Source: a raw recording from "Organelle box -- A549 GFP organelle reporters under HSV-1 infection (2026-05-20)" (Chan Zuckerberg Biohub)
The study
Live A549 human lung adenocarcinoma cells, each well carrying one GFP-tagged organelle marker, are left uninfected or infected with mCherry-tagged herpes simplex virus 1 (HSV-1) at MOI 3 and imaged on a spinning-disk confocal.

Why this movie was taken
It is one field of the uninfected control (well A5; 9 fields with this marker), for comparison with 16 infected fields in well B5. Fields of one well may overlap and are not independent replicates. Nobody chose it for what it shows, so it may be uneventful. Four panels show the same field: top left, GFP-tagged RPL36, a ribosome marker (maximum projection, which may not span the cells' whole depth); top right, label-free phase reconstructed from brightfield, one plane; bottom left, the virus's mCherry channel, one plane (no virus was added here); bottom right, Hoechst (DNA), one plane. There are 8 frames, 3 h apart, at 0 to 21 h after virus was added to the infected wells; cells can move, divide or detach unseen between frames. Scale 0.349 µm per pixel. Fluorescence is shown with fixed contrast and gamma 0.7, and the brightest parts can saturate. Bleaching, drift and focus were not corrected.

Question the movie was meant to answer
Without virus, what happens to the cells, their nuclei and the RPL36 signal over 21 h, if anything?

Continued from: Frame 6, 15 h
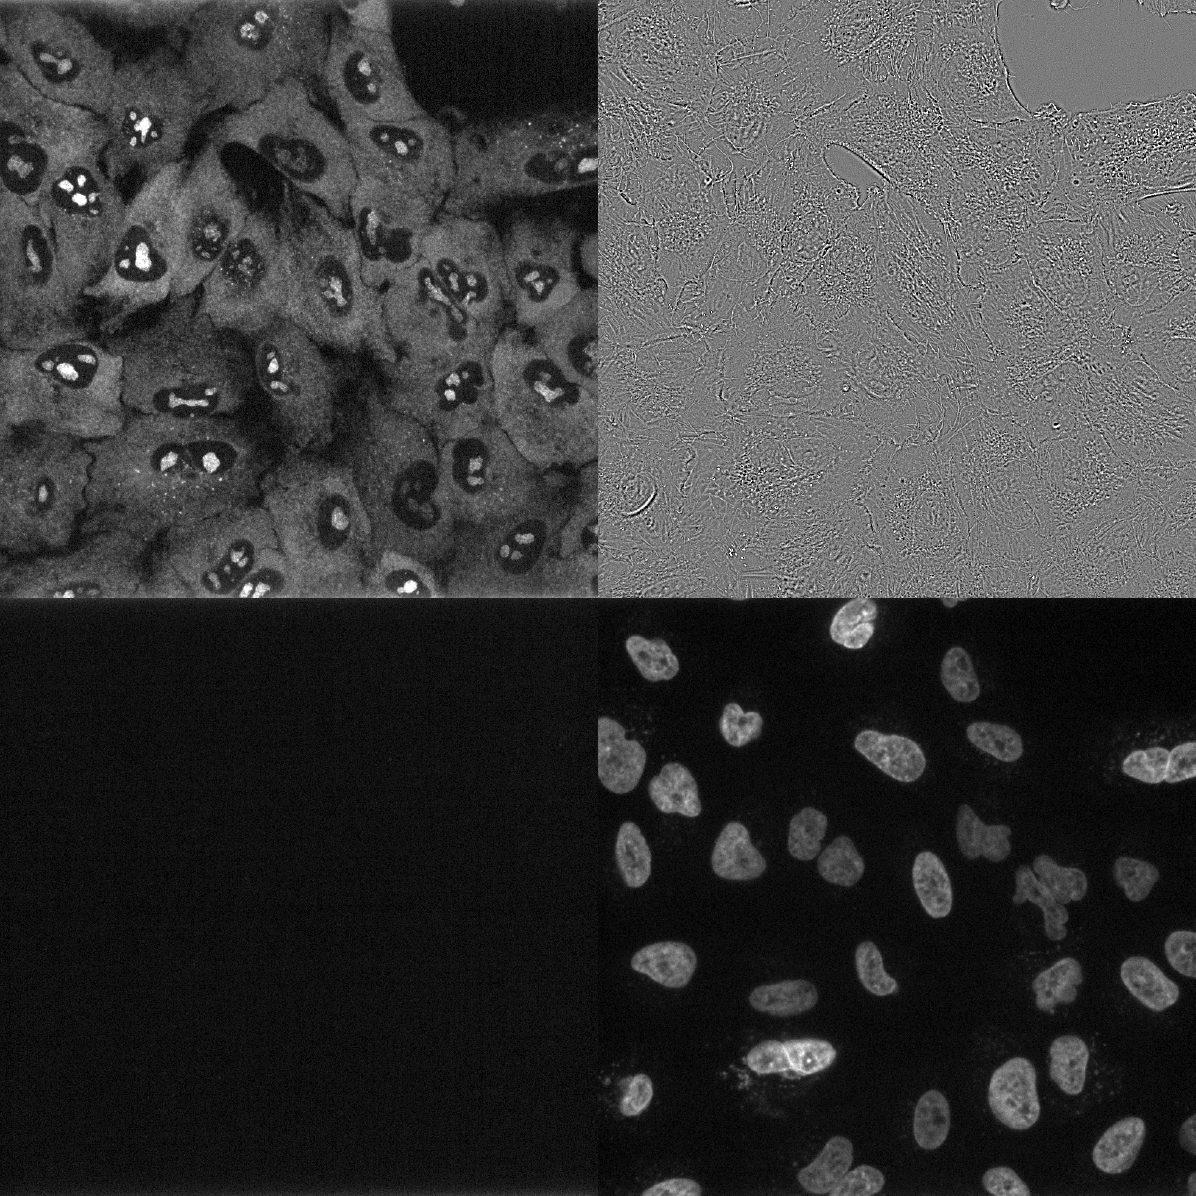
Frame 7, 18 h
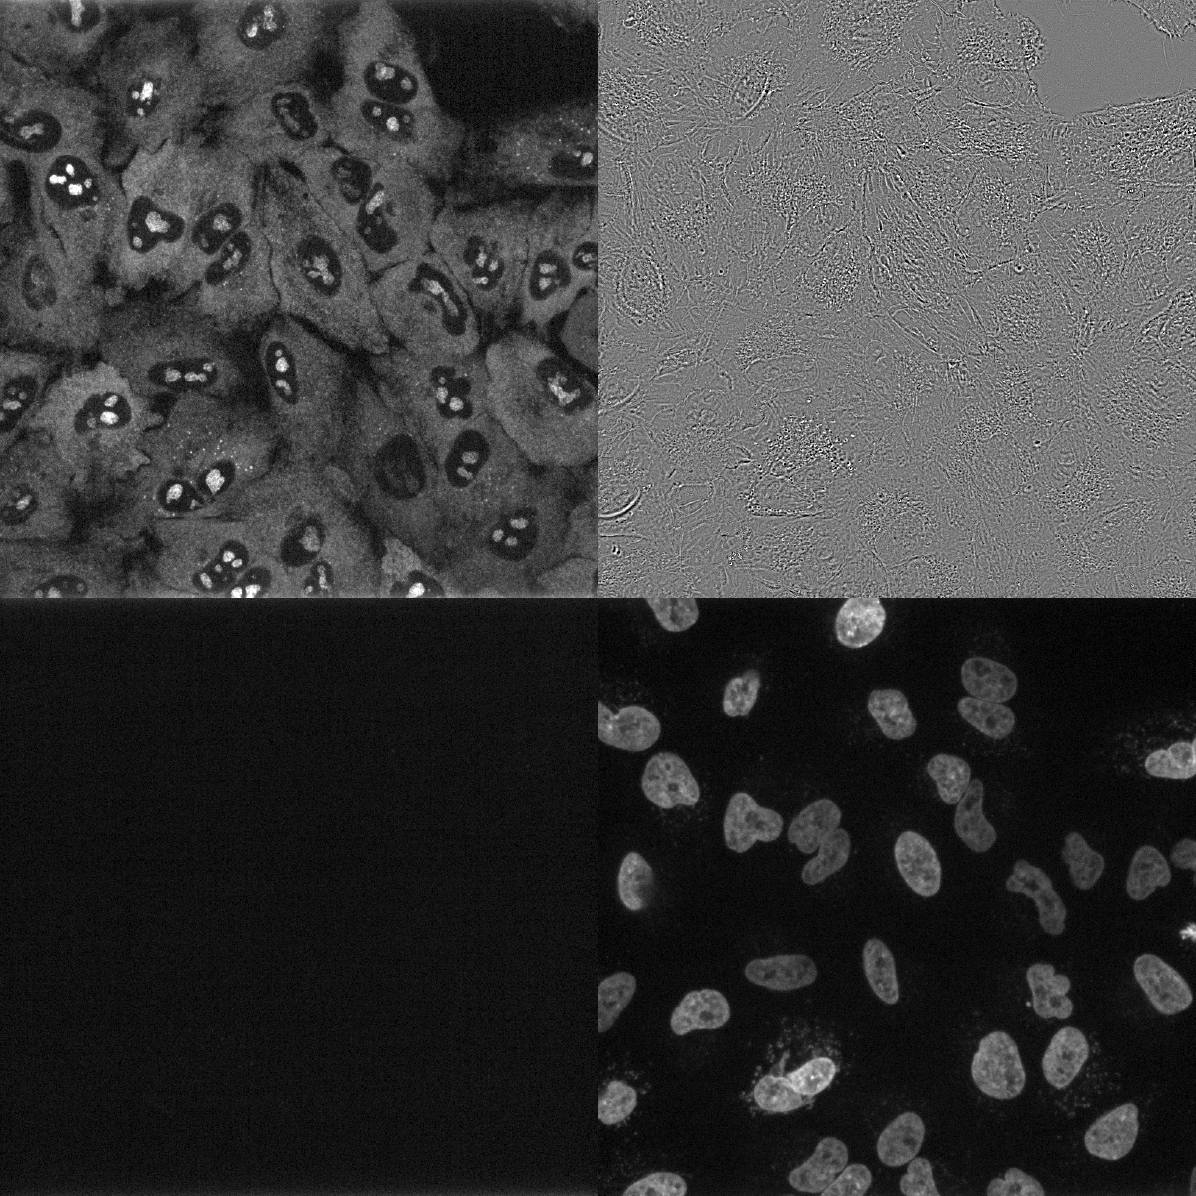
The population is still cycling and building nucleoli. At the edge of the field, one cell has a clumped, intensely Hoechst-bright chromosome mass and even RPL36 without a nucleolus, so it is probably in mitosis. The early-G1 pair with fragmented foci at 15 h now has fewer, larger nucleoli in cleared nucleoplasm, a third case of nucleolar assembly within 3 h. One large oval nucleus with unusually dim nucleoli has been replaced by two smaller ones with similarly dim nucleoli, probably daughters.

Two interphase-like nuclei show less RPL36 contrast. A large oval nucleus, whose nucleoli were already among the dimmest at 15 h, now shows only a faint meshwork. In the other, nucleoli that were bright at 15 h have lost over a third of their signal while the nucleoplasm has brightened; its Hoechst fades across one side, which favours a tilt or depth change. Neither has obvious chromosome condensation, though early prophase or nucleolar stress remains possible. Such dimming can therefore arise without virus.

The paired, Hoechst-bright nuclei have shifted against each other, favouring binucleation over one lobed nucleus. A Hoechst-positive strand now projects from one, and Hoechst puncta in the cytoplasm have roughly doubled since 15 h, suggesting nuclear damage or dye accumulation. Neighbours have almost closed the smooth-edged gap; mCherry stays dark.

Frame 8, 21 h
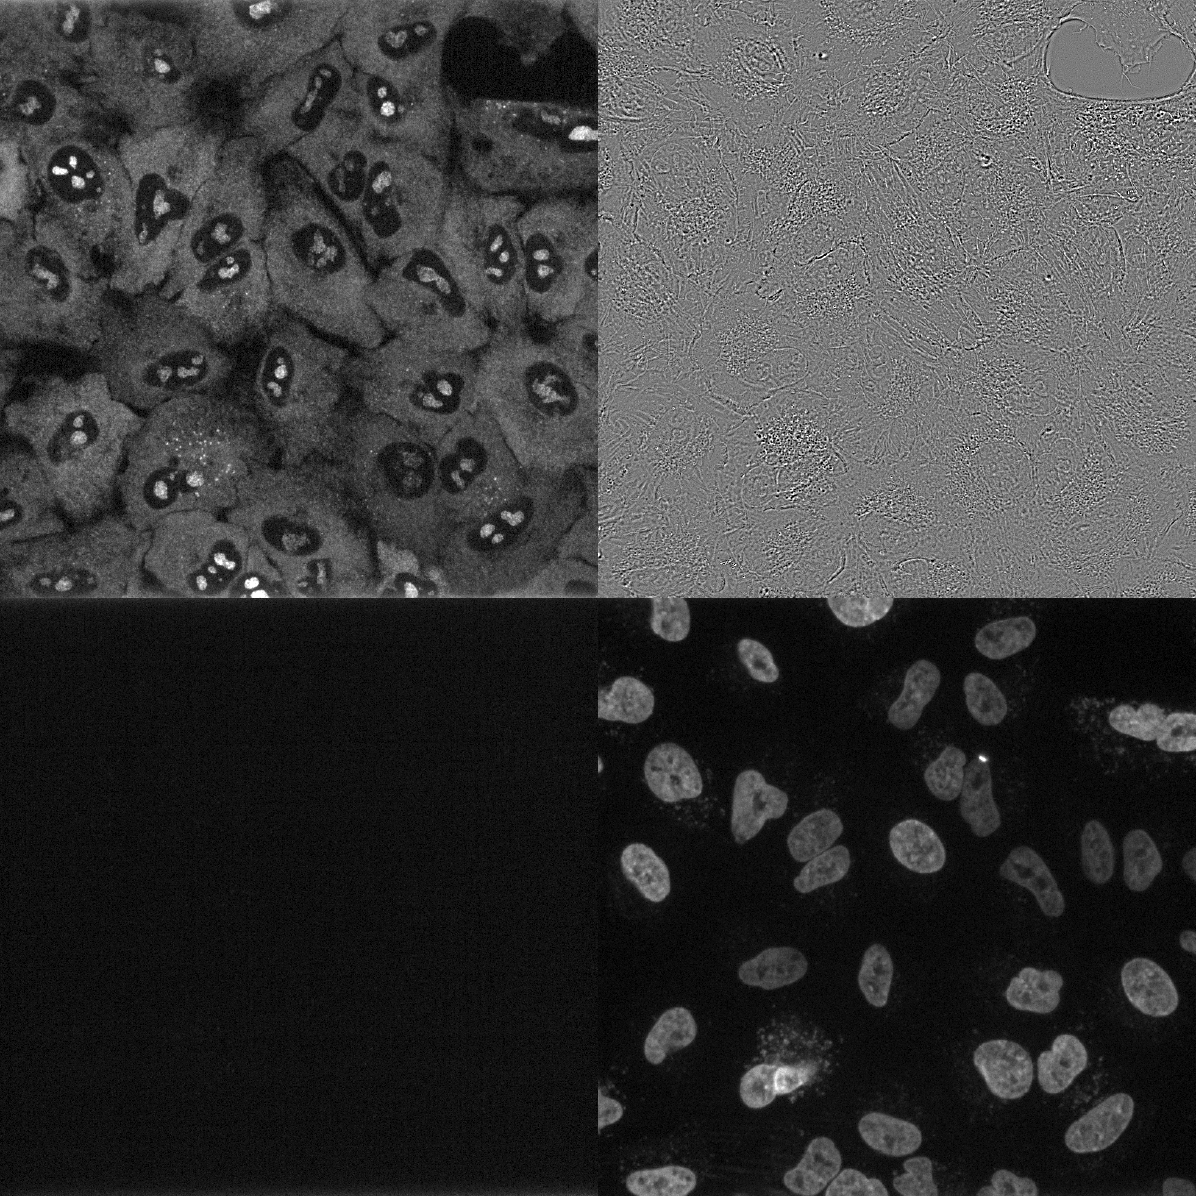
The uninfected sheet ends the series alive, with nucleoli in most nuclei. The two nuclei with weak RPL36 contrast at 18 h argue against prophase: neither has divided. One again has bright nucleoli in dark nucleoplasm and an evenly focused Hoechst outline, so a tilt or depth change fits it well. The large oval has returned to its own usual state, with dim nucleoli, so its change was small; depth or reversible nucleolar stress could explain it.

The mitotic cell's chromosome mass is gone, and a small nucleus nearby is probably a daughter, though the field edge hides the outcome. No clear mitosis is visible now. The Hoechst-bright binucleate cell is deteriorating: one nucleus has collapsed to an intense cap and ring around its nucleolus, its opposite side blurs into the cytoplasm, and little dark nucleoplasm is left there. Hoechst and RPL36 puncta remain dense beside it. Envelope rupture with stress or autophagy is possible, but the cell remains spread. Separately, a tiny, intensely Hoechst-bright body, refractile in phase, has appeared against a healthy-looking nucleus; it may be an apoptotic fragment or debris. Elsewhere, a lobed nucleus has become a smooth oval while another has indented, so interphase nuclei also reshape.

Cells are narrowing the last large opening. Without virus, then, nucleolar loss was mostly mitotic or reversible, and mCherry stayed dark.

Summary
A549 cells build ribosomal subunits in nucleoli and use ribosomes in the cytoplasm; RPL36 marks both pools. From 0 to 21 h, most interphase cells kept bright nucleoli in dark nucleoplasm, consistent with continuing subunit assembly, although RPL36 location does not measure production or translation. Cells spread and crawled into free space, raising cover from about 74% to 96% of the field and shrinking the largest opening from roughly 6,000 to 1,000 µm². Division continued: two cells were in mitosis at 6 h, with compact chromosomes, no nucleoli and nearly even RPL36. By 9 h, each had been replaced by two nuclei with nucleoli. Probable early-G1 daughters at 9, 12 and 15 h carried many small RPL36 foci; those followed with confidence had fewer, larger nucleoli 3 h later, consistent with coalescence. Visible nuclei rose from about 27 to 40, probably through division plus some migration. Two interphase nuclei had weaker RPL36 contrast at 18 h and regained their earlier state by 21 h; one had been dim throughout. One abnormal, Hoechst-bright cell deteriorated late.

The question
Without virus, the sheet stays alive, spreads and divides, while most nuclei keep compact nucleoli. Nucleolar loss accompanies mitosis (6 h) and is reversed by 9 h; a rarer interphase dimming appears at 18 h and recovers by 21 h. Irregular nuclei occur from 0 h, so neither trait alone would indicate infection. Cytoplasmic RPL36 falls by about a fifth from 0 to 3 h, as cells spread, then partly recovers and shows no progressive decline. Hoechst per nucleus falls by about 40%, while the summed nuclear signal falls only about 13%. Sharing dye among more nuclei probably contributes, but an undivided nucleus at the margin also dimmed, so bleaching or dye loss cannot be excluded. mCherry stays dark throughout. For contrast, in one infected field of the same marker, mCherry is evident by 12 h, cells gather into multinucleate masses, and most nuclei lack compact RPL36 nucleoli by 21 h. The movie answers clearly for gross cell behaviour, partly for RPL36 amount and rare events, because this is one field sampled every 3 h. By itself it cannot show what the virus changes.

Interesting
1. The clumped nucleus at 0 h opened, became an apparent binucleate pair, then one half collapsed at 21 h, with a blurred edge, amid RPL36 and Hoechst puncta. This could be delayed failure after abnormal chromatin condensation. The deterioration is clear, its cause is not. Faster imaging with lamin, γH2AX and caspase reporters would test it.

2. Hoechst-positive cytoplasmic specks surround several nuclei by 21 h and are two to three times as many as at 0 h. Two other uninfected fields of the same well show the same rise, so it is not peculiar to this field. RPL36 signal is on average higher at the specks than beside them, but bright RPL36 puncta do not become more numerous across the sheet. Lysosomal dye accumulation, cytoplasmic DNA, autofluorescence or ribosome turnover are possible. I am confident of the increase, but not of what the specks are. LysoTracker, anti-DNA staining, LC3 and unstained or less-illuminated controls would separate these.

3. Interphase nuclei can lose RPL36 contrast and regain it within 3 h. In the clearer case Hoechst also went out of focus on one side, so a tilt or depth change is the likelier cause; reversible nucleolar stress is possible, with low confidence. Full z-stacks every few minutes with fibrillarin, NPM1 and nascent-RNA labelling would decide.

